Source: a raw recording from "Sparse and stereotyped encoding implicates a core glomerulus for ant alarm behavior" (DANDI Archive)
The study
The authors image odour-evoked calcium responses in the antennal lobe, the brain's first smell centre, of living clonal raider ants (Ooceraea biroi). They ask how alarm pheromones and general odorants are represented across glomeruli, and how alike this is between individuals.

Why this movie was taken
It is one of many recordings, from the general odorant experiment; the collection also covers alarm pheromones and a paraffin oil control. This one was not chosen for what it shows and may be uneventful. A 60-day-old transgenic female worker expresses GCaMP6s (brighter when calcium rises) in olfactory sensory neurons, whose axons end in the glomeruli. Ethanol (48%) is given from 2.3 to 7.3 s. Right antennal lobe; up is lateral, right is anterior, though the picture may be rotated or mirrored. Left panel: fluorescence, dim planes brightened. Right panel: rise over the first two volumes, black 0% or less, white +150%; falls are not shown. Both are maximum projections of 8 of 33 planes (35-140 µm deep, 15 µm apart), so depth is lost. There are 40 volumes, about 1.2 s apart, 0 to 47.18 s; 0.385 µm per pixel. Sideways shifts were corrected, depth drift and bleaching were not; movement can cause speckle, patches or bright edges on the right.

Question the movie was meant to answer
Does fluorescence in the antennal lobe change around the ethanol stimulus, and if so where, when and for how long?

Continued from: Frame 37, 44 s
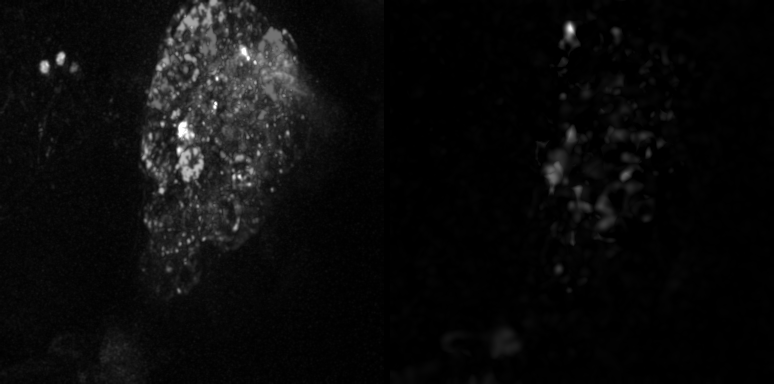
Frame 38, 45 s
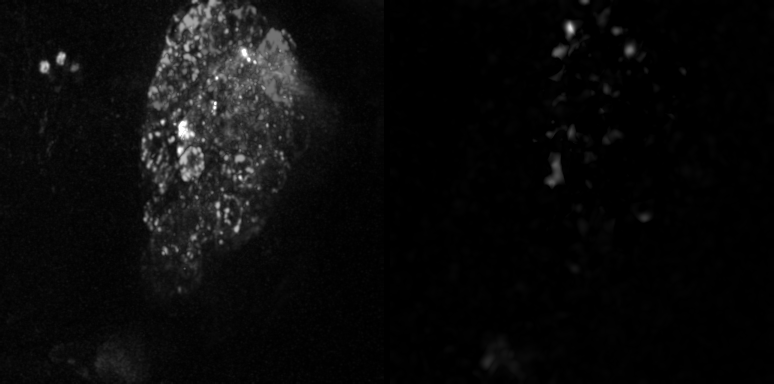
The antennal lobe probably finishes relaxing toward its baseline depth, again leaving the late-brightening terminals as a distinct rise, about 38 s after the odour ended. Within one volume the winding band, the medial bar and the weak rises between them and the patch nearly vanish, while the lobed glomerulus regains its crisp rim. This loss supports reading those rises as displaced terminals rather than late responses.

The late patch narrows to a compact, slightly bent shape, much as at 40 s, and is clearly dimmer than at 44 s. Its broader outline then was probably partly displacement. Compared only at this lobe position, these terminals were about 65% above baseline at 35 s, 35% at 40 s and 30% now. A gradual decline at a matched position fits calcium slowly returning toward rest, with bleaching adding a little.

Small lateral and anterior spots stand out, resembling those at 40-41 s. Their return with this lobe position favours residual misalignment or drift over odour-driven calcium. A small medial crescent also stands out, probably a glomerular rim still off position.

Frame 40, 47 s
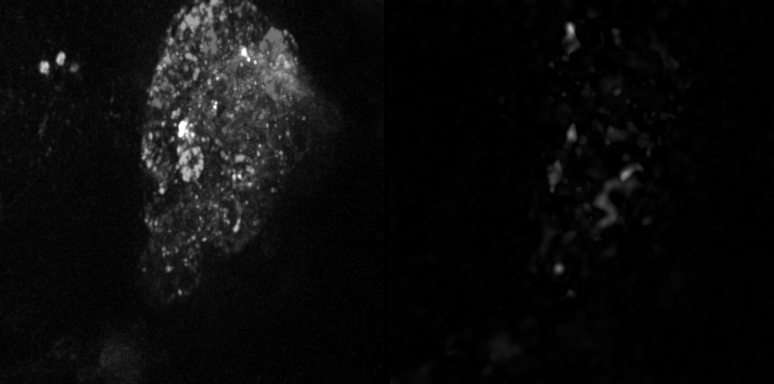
The antennal lobe stays near its baseline depth at 46 s and is probably displaced again at 47 s, so the recording ends without clear evidence of new terminals responding about 40 s after ethanol. The small medial crescent is gone at 46 s and the sharp anterior spot fades by 47 s, as expected of residual misalignment. The winding band, faint at 46 s, then returns with the medial arc and a point near the medial tip, while the resting endings around them rearrange and the anterior zone turns grainier.

The late-brightening terminals narrow at 46 s and look ragged at 47 s, at about 25% above baseline, continuing their slow decline, though the last shift affects the final value. The spot just lateral to them strengthens over both volumes; displacement is likelier than calcium entry.

Overall, the best-supported ethanol response is the small patch at the posterior edge, rising from about 6 s, peaking near 8 s, largely fading by 17 s and back at baseline by about 33 s. A separate, neighbouring group of terminals brightened at 19-21 s and stayed above baseline to the end. Calcium entry there is likely, but its link to ethanol is unproven.

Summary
Olfactory sensory neurons in the ant's antenna send axons to glomeruli in the antennal lobe. When odorant makes them fire, calcium enters their terminals and GCaMP6s brightens. At rest (0 s) the terminals already outlined the lobe. During ethanol (2.3-7.3 s) most showed no clear response. The exception was a small patch at the posterior edge, level with the lobed glomerulus, probably one glomerulus or a few neighbours. It rose from about 6 s, peaked near 8 s at about 70% above baseline, had largely faded by 17 s and was back at baseline by about 33 s. A tiny spot just lateral to it may have responded more briefly, until about 11 s.

A second patch, about 7 µm anterior, between the first and the lobed glomerulus, brightened at 19-21 s, some 12-13 s after the odour ended. It also reached about 70%, stayed bright to about 36 s and declined to about 25% at 47 s. It is a different group of terminals, not the first one returning.

From 18 s the lobe was probably displaced in depth repeatedly, notably at 24-25, 31, 36, 42 and 47 s. Crescents, bands and spots appeared as resting endings rearranged, then receded as the lobe relaxed.

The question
The movie answers this partly. Fluorescence probably rises in response to ethanol in one small posterior patch: the 6, 8, 12 and 17 s frames show it start, peak and fade in a constant place, before the strong movement. It falls to half its peak about 5 s after the maximum. The rest of the lobe shows no convincing response during the odour, although weak or deep ones could be missed. Another ant given the same ethanol shows an early patch at a similar posterior site, which supports an odour cause, but a second ethanol trial in this ant shows no comparably strong one.

The late patch, seen at 22, 30 and 40 s, is outside the stimulus, so its link to ethanol is unproven. The widespread rises at 38 s and the medial band at 47 s are probably displacement. One trial without its own control cannot prove that ethanol was the cause.

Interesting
1. Two neighbouring groups of terminals brighten in turn, at 6-8 s and 19-21 s. The second appears as a cluster of grains while nearby endings stay unchanged, and it survives repeated displacements, so calcium entry is likelier than drift. It could be a delayed response, lingering ethanol acting on other receptors, or spontaneous firing. Confidence is moderate for calcium and low for the cause. Finely spaced planes, a calcium-insensitive reference dye and repeated ethanol and blank trials would separate these.

2. Many glomeruli look like rings with dim cores, clearest at 25 and 36 s. Sensory terminals may occupy mainly the glomerular rim, leaving the core to other neurons, as honeybee axon stainings suggest (PMC4148592). Confidence is moderate, because projection hides depth. Staining synapses and sensory axons in fixed brains would test this.

3. Strong displacements recur about every 5-7 s from 18 s. Muscle contraction or haemolymph pumping could drive them. Ethanol is an unlikely trigger, since the other ethanol trial in this ant shows far less movement over the same period. Confidence is moderate for repeated movement but low for its cause or true rhythm, given 1.2 s sampling. Fast single-plane imaging with muscle or heartbeat recording, plus blank trials, would help.

